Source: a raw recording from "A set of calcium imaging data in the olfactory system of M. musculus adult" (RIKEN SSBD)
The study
In vivo two-photon GCaMP imaging of the adult mouse olfactory system (sensory neurons, their axon terminals in glomeruli, and mitral/tufted cells), comparing activity during nasal airflow and during odors at several dilutions.

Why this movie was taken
It is one of a series of odor trials. The mouse is tracheotomized, with artificial sniffing, one cycle per 0.6 s (inferred). The field is olfactory bulb with GCaMP3 in mitral/tufted cells (dendrites in glomeruli, inferred). The odor is eugenol 1:1000 (dilution from the file name). Stimulus times were not recorded; onset near 55 s is inferred from signal timing in sampled trials. Both panels show the same 509 x 509 µm field. Left: fluorescence in gray. Right: dF/F against the mean of 48-53 s; black no change, red +30%, yellow +80%, white +150% or more, blue -25%, cyan -50%. There are 88 frames, 0.429 s apart, from 39.9 to 77.3 s of an 81 s recording, as a 3-frame running mean. Motion and bleaching are uncorrected, detector offset is not subtracted, and single sniffs cannot be resolved; fast flicker or banding may be aliasing.

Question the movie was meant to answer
Does fluorescence in this field change around the inferred odor time, and if so where, when and in which direction?

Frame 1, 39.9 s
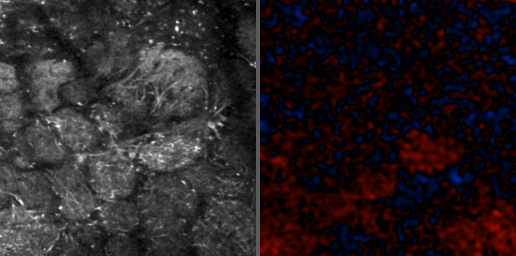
The mitral and tufted cells, the bulb's output neurons, fill this patch of olfactory bulb with their apical dendrites, which branch into tufts inside rounded glomeruli. The largest glomerulus shows the tuft best, as a fan of GCaMP3-filled branches, and the darker gaps between glomeruli probably hold periglomerular cell bodies and vessels. From other work, sensory neurons expressing the same receptor converge on a glomerulus and release glutamate onto these dendrites, while local interneurons inhibit the dendrites and the sensory terminals. Calcium entering during excitation brightens GCaMP3, so each glomerulus reports one receptor channel's input after local processing. Eugenol should excite some channels and may suppress others; airflow alone can also drive sensory neurons, partly mechanically.

About 15 s before the inferred odor onset, the network is not uniformly at rest. The elongated glomerulus below the large one, a rounder neighbour, and tissue farther along the same side sit modestly above their 48-53 s level, while the large glomerulus is near it and a small area beside the elongated one is slightly below. Because the elongated patch follows a glomerular outline, it probably reflects fluctuating sniff-driven or spontaneous calcium; the broader elevation could also include bleaching or slow drift.

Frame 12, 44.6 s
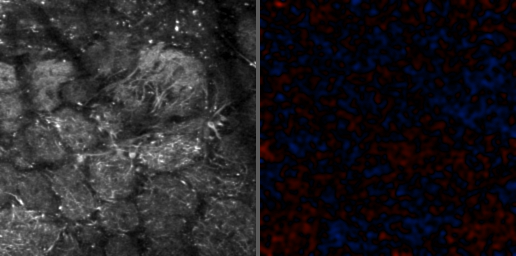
The output-neuron tufts are still fluctuating around their pre-odor level, with no sustained response. The elongated glomerulus loses most of its early elevation by 40.8 s but regains about 6% near 41.2 and 44.2 s, with a smaller rise near 42.5 s, and its rounder neighbour rises about 6-7% near 41 and 42.5 s. The tuft field at the corner beyond them dims, brightens again near 42.9 s and then weakens, as the dimmer glomerulus between them dips slightly below reference. By 44.6 s only faint, patchy differences remain, and the large glomerulus has stayed near its reference level.

This return and recurrence argues against bleaching or steady drift as the main cause, which the first note left open. The spacing of about 1.5 s is what a 0.6 s sniff looks like when sampled every 0.429 s, so the likely source is airflow-driven input on every sniff, shaped by local inhibition, rather than slow waxing and waning or activity passing between glomeruli. Frame averaging shrinks this rhythm several-fold, so the true sniff-by-sniff calcium swing is probably larger. The tissue barely shifts sideways, so motion in the plane contributes little.

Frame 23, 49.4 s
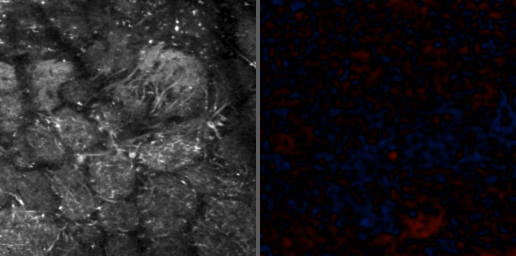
Output neurons are still cycling through weak, glomerulus-specific calcium rises, with no sustained response. The elongated glomerulus and its rounder neighbour, which has a mesh-like tuft, move in step: both are raised by 3-5% at 45.5 s, slightly below reference at 46.3 s, raised again at 48.5 s and down by 49.4 s. The larger round glomerulus directly below the elongated one stays flat. A small patch of tufts toward the bottom edge, just beyond that round glomerulus, follows another course: it dims at 45.5 s but rises at 48.5 s and stays raised at 49.4 s as the other two fall, so the fluctuation is not one shared brightness change.

Shared airflow drive, filtered by each receptor channel's sensitivity and local inhibition, probably explains the paired rhythm. Sampling a 0.6 s sniff every 0.429 s would produce a false rhythm of about 1.5 s, and these two glomeruli repeat at that interval. The bottom-edge patch does not, so its bouts are more likely spontaneous or slowly modulated.

At 49.4 s a compact rise falls on a bright cell body between the glomeruli, perhaps a juxtaglomerular tufted cell firing.

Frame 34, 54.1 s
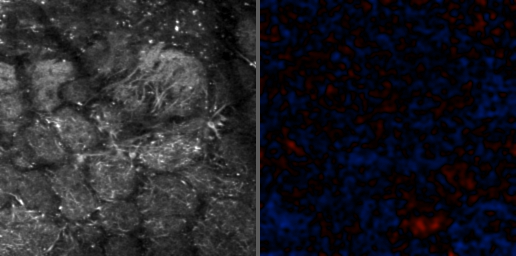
The output neurons remain in their airflow-driven or spontaneous regime, with no field-wide or sustained response just before the inferred odor onset. Calcium in the elongated glomerulus rises at 50.2 s, falls, and is weakly up again at 51.9 and 53.2 s. The bottom-edge tufts follow a different course: they drop below reference from 51.1 to 52.4 s, recover at 53.2 s and are clearly raised at 54.1 s, while the corner tufts dip. Separate receptor channels and local inhibition could produce this mismatch, though aliasing still limits any timing claim.

The bottom-edge rise could be the first odor-driven excitation, but this glomerulus was also raised at 49.4 s, so it must persist to count.

The cell body that was raised at 49.4 s sits below reference from 51.9 to 53.2 s. Calcium clearing after a brief burst would fit, especially because its own rise inflated the reference mean; slight motion remains possible.

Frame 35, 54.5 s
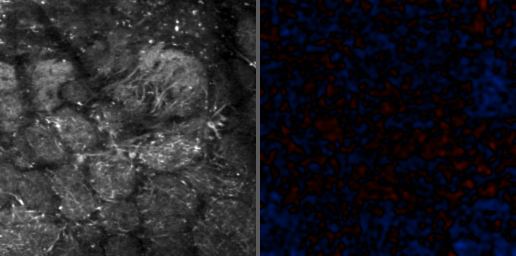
The bottom-edge tufts did not hold their calcium rise: the clear elevation at 54.1 s is gone by 54.5 s, and that glomerulus is back near or slightly below its reference level. This fails the persistence test set in the last note, so the rise was probably another airflow-driven or spontaneous bout rather than the start of a eugenol response. Because each image averages three samples, so abrupt a loss implies a brief bout, with calcium probably cleared or extruded from the dendrites once excitation ended; aliasing of the sniff cycle or slight motion could exaggerate it.

Elsewhere, the elongated glomerulus and a rounded one across the field from it move from slightly below to slightly above reference, while the corner tufts stay low. These shifts are no larger than the earlier fluctuations. The output neurons therefore show no identifiable odor response yet, neither excitation nor suppression.

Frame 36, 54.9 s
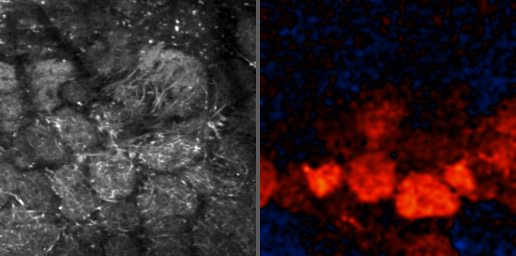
Eugenol has now probably reached the nose, because several output-neuron glomeruli gain calcium together within one frame, far beyond any earlier fluctuation. The round glomerulus below the elongated one rises by roughly 30%, as do the adjoining small one and part of the next along the row, and the mesh-like one rises by about 25%. Weaker rises appear in the tufts between the large glomerulus and this row, at both side margins and in a glomerulus at the bottom edge. Dark gaps still separate the active glomeruli, as expected if distinct receptor channels drive sensory-neuron glutamate release onto their own tufts.

The elongated glomerulus rises only faintly, by about 7%, no more than its airflow swings, so its receptors are probably poorly activated by eugenol or its input is held down by inhibition. The large glomerulus stays near reference, but so does everything else in its part of the field, which may have been scanned just before the response began. Its silence is therefore not yet informative. A thin process below the row also rises, perhaps a dendrite of an active cell. The lower corners were already slightly low, so suppression is not shown. Frame averaging blurs the onset and dilutes its first step; persistence remains to be seen.

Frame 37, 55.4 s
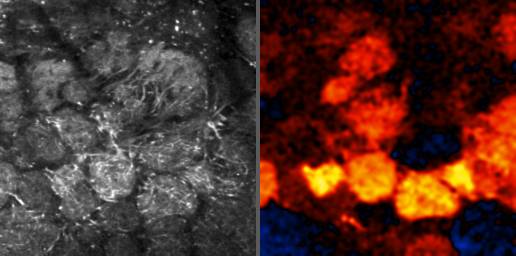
The eugenol response now passes the persistence test: the glomeruli that led it keep gaining calcium, to about 60-70% above reference, and more channels join. A dim glomerulus beside the large one and a small round one next to it, at or slightly below reference at 54.9 s, now rise by about 25-40%. Their delay need not mean weaker or slower input. Every responsive structure in that part of the field joins only now, while structures scanned later in the same image had already begun, so line-by-line scanning across an abrupt onset is the simplest explanation. Frame averaging also builds a step gradually, so the climb does not give true kinetics.

The large glomerulus still sits near reference although tissue at the same level is responding, so eugenol probably drives its sensory neurons poorly. A thin process along its edge rises, perhaps a dendrite serving an active neighbour. The elongated glomerulus goes from faintly raised to about reference or slightly below beside strongly excited neighbours, and the lower corners deepen. Periglomerular and short-axon cells could impose such inhibition, but these dips are still only a few percent and need to last.

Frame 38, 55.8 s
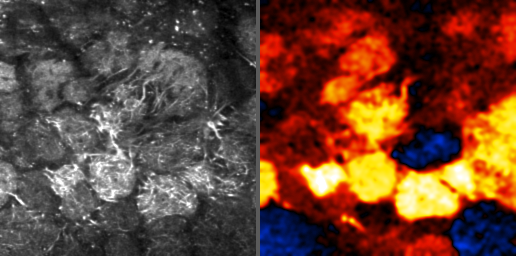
Eugenol is now strongly exciting most of this field and may be starting to suppress a few channels. The leading glomeruli reach roughly 90-120% above reference. The mesh-like glomerulus climbs in near-equal steps over three frames, which is what the running mean makes of one abrupt calcium jump; the round glomerulus and the small row glomerulus add a larger third step, so their excitation probably kept growing. The tufts between the large glomerulus and the row gain from about 30% to 70%; part of that lag can come from scan timing, part from growing excitation. The process along the large glomerulus's edge brightens with them and appears continuous with them, so it is probably one of their dendrites. Weaker rises emerge in glomeruli at the margin beside the large glomerulus's dim neighbours.

The elongated glomerulus is on average only about 5% below reference, with its core down 15-20%, and the lower corners are down about 5-10%. The elongated dip follows that glomerulus's outline while its neighbours brighten. Its output neurons had shown ongoing airflow-linked calcium, so loss of that activity through interneuron inhibition of tufts or sensory terminals is likely, though the movie cannot identify the cells responsible. Out-of-focus light from its bright neighbours could hide part of the fall.

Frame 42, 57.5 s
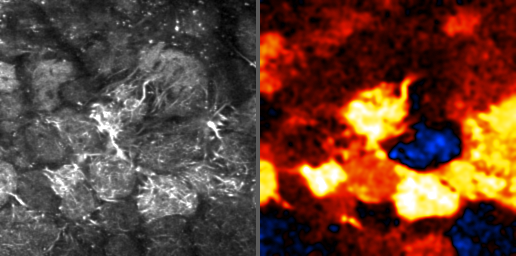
The output neurons now split by the time course of their response: some glomeruli hold their calcium while others lose it with eugenol probably still present. The dim glomerulus beside the large one and its small round neighbour peak near 45% and 60% at 56.2 s and are almost back to reference by 57.1 s. The mesh-like glomerulus in the row falls from about 95% to 45%. Meanwhile the round glomerulus below the elongated one stays well above 100%, and the tufts between the large glomerulus and the row reach about 100% at 56.7 s and hold there, with their attached process still raised.

Such selective loss argues against the odor simply leaving. Sensory-neuron adaptation, or delayed inhibition of terminals and tufts by local interneurons, could cut drive in particular channels; the fast falls, stretched by frame averaging, suggest an abrupt drop in firing. A cell body between the mesh-like and round glomeruli is still brightening, to about 80%, as the mesh-like tuft fades, so it does not simply mirror that tuft.

The elongated glomerulus stays suppressed and deepens slightly, to about 8% on average and 20-25% in its core, which strengthens the inhibition reading. The lower corners recover almost to reference, so suppression also has glomerulus-specific timing.

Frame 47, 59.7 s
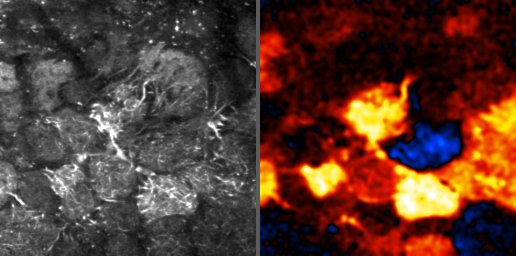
Excited output neurons have moved from abrupt onset to slow, channel-specific change, with most channels declining while a few still gain. The round glomerulus below the elongated one slips from about 125% above reference toward 115%, and the tufts between the large glomerulus and the row fall from nearly 100% to 80% with their attached process. The glomeruli at the margin beyond the elongated one lose more, from about 80% to 55%, and a bright cell body there halves its signal. The mesh-like glomerulus's fast fall slows as it reaches about 25%. In contrast, the bottom-edge glomerulus climbs from about 26% to 38%, and a cell body at the far side of the mesh-like glomerulus also gains.

In other bulb recordings GCaMP3 behaves as a slow integrator of sniff-by-sniff activity [PMC4429559], but calcium held for seconds still implies repeated input. A small ripple in the round glomerulus, near the spacing expected for an aliased sniff, supports sniff-driven renewal. The sag could reflect sensory-neuron adaptation, presynaptic inhibition or adaptation within the bulb; in other experiments, repeated odor reduced mitral/tufted output while sensory input stayed nearly stable [PMC8474650].

The elongated glomerulus keeps deepening, to about 12% below reference, as its excited neighbours weaken, so its inhibition is still building or scattered light from those neighbours had masked part of it.

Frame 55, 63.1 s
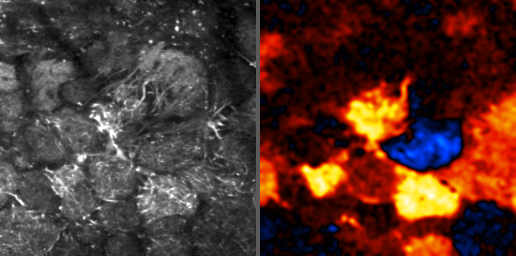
The output neurons remain in a sustained odor-driven state with no sign of an offset, but each receptor channel runs its own course. The round glomerulus below the elongated one slips to roughly 100% above reference, the tufts between it and the large glomerulus to about 65%, and the small row glomerulus to about 85%. The margin glomeruli fall further, to about 35-55%, and the mesh-like one to about 20%, with a thin rim staying higher, perhaps a neighbouring cell's process. The bottom-edge glomerulus instead goes on gaining, to nearly 50% at 62.3 s, before easing slightly, and the cell body at the far side of the mesh-like glomerulus climbs to about 40%. These late risers could receive slowly growing input or be losing inhibition.

Bleaching or a general loss of airflow should not raise some channels while lowering others. Channel-specific sensory adaptation, presynaptic inhibition or adaptation within the bulb fits better.

The elongated glomerulus deepens to about 16% below reference, and 25-30% in its core, and its dip reaches slightly farther toward the large glomerulus. Suppression that builds over several seconds suggests slowly strengthening inhibition or progressive loss of its baseline drive; fading light from its neighbours could add to it. The lower-corner dips only fluctuate.

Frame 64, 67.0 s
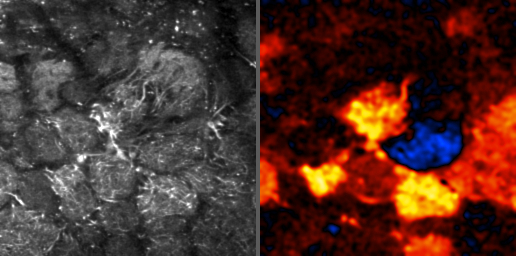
The output neurons stay in the odor-driven state, with calcium still sagging slowly, and the last frame hints that drive may be starting to end. The round glomerulus below the elongated one holds near 100% above reference until about 64 s, then eases to roughly 80% by 66.6 s and 70% at 67.0 s. The tufts near the large glomerulus ease to about 55%, the margin glomeruli to about 30% and the bottom-edge one to about 40%, while the mesh-like glomerulus stays near 20%, as if its earlier fall had reached a plateau of weak residual input.

The elongated glomerulus, now at its most suppressed, holds about 17% below reference until 66.6 s, and its dip then eases to about 14% and recedes slightly on the side toward the large glomerulus. Both lower corners, low at 66.6 s, are slightly above reference at 67.0 s. Weakening excitation with easing suppression would fit fading eugenol input, but the corners have recovered and dipped before, and the last step could be sniff aliasing. Only a continuing fall in the next frames would establish an offset.

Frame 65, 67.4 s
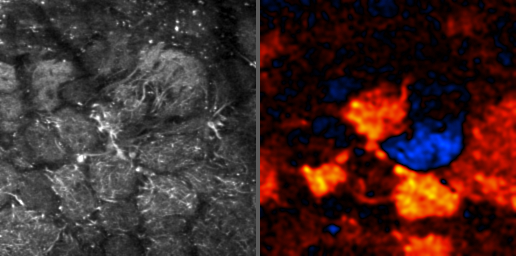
Eugenol drive is now probably ending: the fall hinted at in the last note continues and is shared by most of the excited output-neuron glomeruli. The round glomerulus below the elongated one drops from about 70% to 50% above reference, the tufts near the large glomerulus from about 55% to 35%, and the small row glomerulus from about 75% to 45%. The mesh-like one leaves its plateau near 20% for less than 10%. After the slow sag, such a step fits sensory input stopping while calcium clears from the dendrites; frame averaging softens the true drop. The bottom-edge glomerulus holds near 40%, and a cell body between the mesh-like and round glomeruli gains slightly, so the loss is not universal.

The small round glomerulus beside the large one's dim neighbour, a transient responder, now dips slightly below reference, while that dim neighbour sits at reference. Adapted sensory terminals or lingering inhibition could reduce the small one's airflow-driven activity, if the dip lasts.

The elongated glomerulus stays about 15% down, and its dip spreads back toward the large glomerulus, so the easing suggested at 67.0 s did not hold. Suppression outlasts the first loss of excitation.

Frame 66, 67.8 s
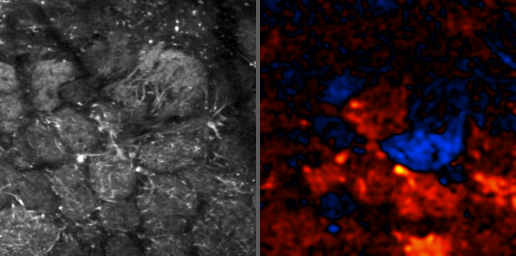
The eugenol offset is now well established, because most excited output neurons lose calcium again, and the round glomerulus does so faster. It falls from about 50% to 20% above reference, the small row glomerulus and the tufts near the large glomerulus to roughly 10-15%, and the upper margin tissue to reference or just below. Sensory drive has probably stopped, though frame averaging spreads the drop and hides the true clearance rate.

The bottom-edge glomerulus still holds about 40% and the lower margin tufts about 25%, so input or firing may outlast the odor in some channels. A bright cell body with a short process between the elongated and round glomeruli gains calcium as its neighbours lose theirs, from about 50% at 67.0 s to 60%, and near 90% at its brightest point. Slow somatic clearance cannot produce a rise, so this cell is probably firing more as the odor ends.

The dip persists in the small round transient responder, near 8%, but not in the dim glomerulus beside it. The large glomerulus itself stays at reference, with only a faint dip along its edges. The elongated glomerulus stays suppressed, and its dip extends toward the margin. Lingering inhibition or adapted airflow responses could explain this post-odor depression.

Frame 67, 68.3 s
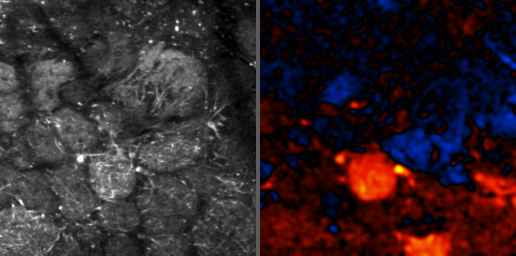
As eugenol drive fades, the output-neuron tufts of the mesh-like glomerulus become excited again, rising from about 13% to 37% above reference in one frame while their neighbours fall. The rise fills the glomerulus's outline and its branches brighten in the raw fluorescence without any sideways shift, so motion is unlikely. This channel lost most of its calcium early in the odor and showed airflow-paced calcium beforehand, so an OFF response fits: released from inhibition, its tufts may rebound or regain airflow input. A sniff-driven or spontaneous bout remains possible, and the rise must persist; frame averaging probably understates it.

The round glomerulus clears further, from about 20% to 10%, and the tufts near the large glomerulus are at reference, so their drive has largely ended. The bottom-edge glomerulus stays near 40%. Two cell bodies bordering the mesh-like glomerulus stay high and gain only a little more, one having started before the tufts, so they may belong to the same excited group without copying its time course.

The upper margin glomerulus level with the gap between the large and elongated ones, strongly excited by eugenol until a second ago, overshoots to about 13% below reference, as adapted input or lingering inhibition would produce. The elongated glomerulus recovers to about 9% below reference, as if its inhibition is starting to lift.

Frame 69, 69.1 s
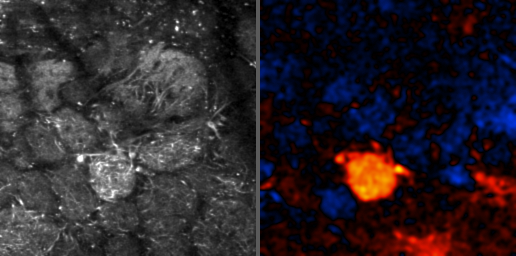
The mesh-like glomerulus's output neurons sustain their post-odor excitation, climbing from about 37% to 52% above reference, with smaller gains in the second step. This passes the persistence test and favours an OFF response over a single-sniff bout. Most of the jump probably came early, with calcium now held by continued firing or regained airflow input. Two bordering cell bodies show no matching rise, but a third, at the tip of the elongated glomerulus and below reference during the odor, climbs with the tufts to about 10% above it. That cell is probably a tufted cell of the same channel, so the response may not be confined to the dendrites.

As these tufts brighten, an adjoining glomerulus on the side away from the round one dips to about 7% below reference, and the tufts between the large glomerulus and the row slip slightly below it too. Lateral inhibition from the rebounding channel could contribute, but adaptation or lingering inhibition after the odor would look the same. The upper margin glomerulus deepens to about 16% below reference.

The bottom-edge glomerulus finally loses calcium, to about 23%, so its drive is also fading. The elongated glomerulus recovers to within about 5% of reference across most of its area, consistent with its odor-period inhibition lifting.

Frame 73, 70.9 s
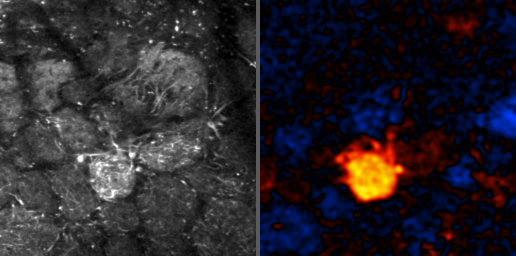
The mesh-like glomerulus's output neurons have reached a plateau of post-odor excitation, rising from about 52% to 70% above reference by 70.0 s and then holding. GCaMP3 in the round glomerulus lost most of its signal within about two seconds of the odor ending, so firing or input to the mesh-like tufts is probably continuing. The cell body at the tip of the elongated glomerulus climbs with them, to about 30%, and a short process leaving the glomerulus beside it also brightens, perhaps the dendrite of this tufted cell.

The elongated glomerulus, suppressed throughout the odor, goes slightly above reference, strongest at 70.0 s and weakening by 70.9 s. Its inhibition has therefore lifted, but this overshoot of about 7% is within its pre-odor range, so returning airflow or spontaneous activity explains it as well as rebound.

The adjoining glomerulus's dip does not deepen while the mesh-like tufts gain calcium, which weakens the lateral-inhibition idea from the last note. The bottom-edge glomerulus returns to reference and the lower margin tufts fade, so the remaining odor-excited channels are clearing. The depression of the upper margin glomerulus persists near 18%.

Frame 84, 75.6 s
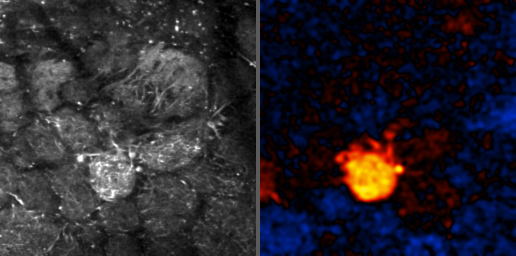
The mesh-like glomerulus's output neurons hold their post-odor excitation at about 60-75% above reference with only slight sag, more than seven seconds after the rise began. GCaMP3 in the odor-excited glomeruli cleared far sooner, so firing is probably being renewed. Airflow-driven input released from inhibition is the simplest source, and the glomerulus ripples at about 1.5 s, as an aliased 0.6 s sniff would. Mutual excitation among its tufted cells could help, though slice work found inhibition favoured over recurrent excitation within glomeruli [PMC8664379]. A bordering cell body beside the elongated glomerulus stays equally high and is therefore probably an active tufted cell.

The elongated glomerulus stays weakly raised, strongest at 71.3-71.7 s, so its suppression has not returned. The small patch of tufts just beyond the round glomerulus, which had bouts before the odor, has another of about 10-15% at 72.6-73.9 s. It ends before a separate rise of a few percent begins in the round glomerulus at 75.6 s, so this is not one spreading wave. A left-margin glomerulus excited by eugenol rises again by about 10-15%.

The upper margin depression eases to about 14%, consistent with slow recovery from adaptation or inhibition. The bottom-edge glomerulus instead slides to about 10% below reference, with the lower-left corner similarly low: a late depression after its long excitation, or slow drift.

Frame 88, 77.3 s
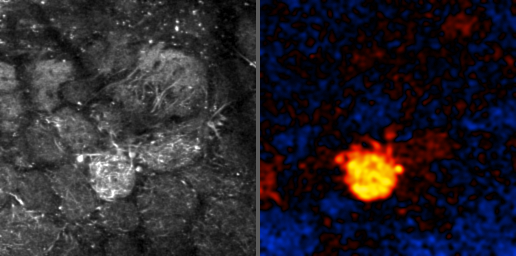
The mesh-like glomerulus's output neurons are still in their post-odor excited state when the movie ends, about nine seconds after it began. Their calcium eases to about 60% above reference by 76.9 s and regains about 70% at 77.3 s. The elongated glomerulus follows a similar course, weakly raised at 76.0 s, almost at reference by 76.9 s, then raised again. The pair also moved together before the odor, so shared airflow drive probably rides on the sustained excitation, with the 0.6 s sniff appearing as a false rhythm of about 1.5 s. The bordering cell body stays high without a clear dip, as expected if somatic calcium smooths brief changes in firing.

The round glomerulus's weak rise, about 5%, peaks at 76.0 s and is gone by 76.9 s, so it was a passing bout rather than returning eugenol drive. Most odor-excited and odor-suppressed channels are thus near reference, and the upper margin depression eases to about 7%. The bottom-edge glomerulus and the lower corners end about 10% low, and the left-margin glomerulus about 10% high, so the field has not fully returned to its pre-odor state. How the mesh-like channel's excitation ends remains unknown.

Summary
Mitral and tufted cells receive odor input through tufts in glomeruli, each fed by sensory neurons of one receptor type and shaped by local inhibition. From 39.9 to 54.5 s their calcium showed only weak fluctuations. The elongated and mesh-like glomeruli moved in step every 1.5 s or so, as an aliased 0.6 s sniff would appear, so airflow probably drove them. At 54.9 s several glomeruli became excited together, and by 55.8 s the leaders reached about 90-120% above reference. Responses then diverged: two dim glomeruli had largely recovered by 57.1 s, the mesh-like one fell to about 20%, the round one stayed near or above 100% until about 64 s, and the bottom-edge one kept gaining until about 62 s. The elongated glomerulus sank gradually, from about 5% below reference at 55.8 s to about 17% at 64-66 s. Adaptation and inhibition probably set these differences. Excitation collapsed in most channels from about 67 s, and suppression of the elongated glomerulus lifted by about 70 s. From 68.3 s the mesh-like glomerulus instead became excited again, holding near 60-75% until the movie ended at 77.3 s. The large glomerulus changed little.

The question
Yes. Fluorescence rises at 54.9 s, close to the inferred odor onset, mainly in the round glomerulus, its row neighbours, the tufts near the large glomerulus and the margins. It falls in the elongated glomerulus, starting by 55.8 s and deepening for several seconds, and less steadily in the lower corners. Most rises end around 67-69 s; the mesh-like glomerulus rises again from 68.3 to 77.3 s. Two sibling eugenol trials of this field repeat the onset within a frame, the elongated suppression and the late mesh-like excitation, so these are not chance events. The answer remains partial: without recorded stimulus times or a blank trial, eugenol as the cause is inferred. Line scanning and frame averaging hide true latencies, including the apparent delay of the dim glomeruli, and the unsubtracted detector offset makes the percentages underestimates. Sideways motion is negligible, but focus and slow drift leave small changes uncertain.

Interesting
1. The mesh-like glomerulus is excited at onset, fades during the odor, then stays active for nine seconds afterward, with bordering cell bodies also raised. This could be an OFF response released from inhibition; juxtaglomerular cells with OFF responses, and rebound firing after odor inhibition, are known [PMC3578271]. Recurrent excitation among its cells is a weaker alternative, since slice work favours inhibition within glomeruli [PMC8664379]. The persistence is certain and repeats in the sibling trials; the mechanism is a guess. Blank trials, varied odor durations, stopping airflow and interneuron silencing would test it.

2. The elongated glomerulus's suppression follows its outline, builds over several seconds and outlasts the first loss of its neighbours' excitation, suggesting channel-specific inhibition of ongoing airflow input. I am fairly confident in the suppression, but not in its source, and scattered light from bright neighbours may hide its early part. Imaging sensory terminals, stopping airflow and blocking GABA receptors would separate reduced input from inhibition of the tufts.

3. The upper margin glomerulus, strongly excited by eugenol, drops to about 18% below reference after the odor and recovers over some nine seconds, perhaps because adaptation or lingering inhibition weakens its airflow responses. It repeats in both sibling trials, so I am fairly confident in the undershoot but not its cause. The small round transient responder dips only about 11%, for two to three seconds, and its dim neighbour hardly at all. Terminal imaging with airflow pulses at varied post-odor delays would test this.

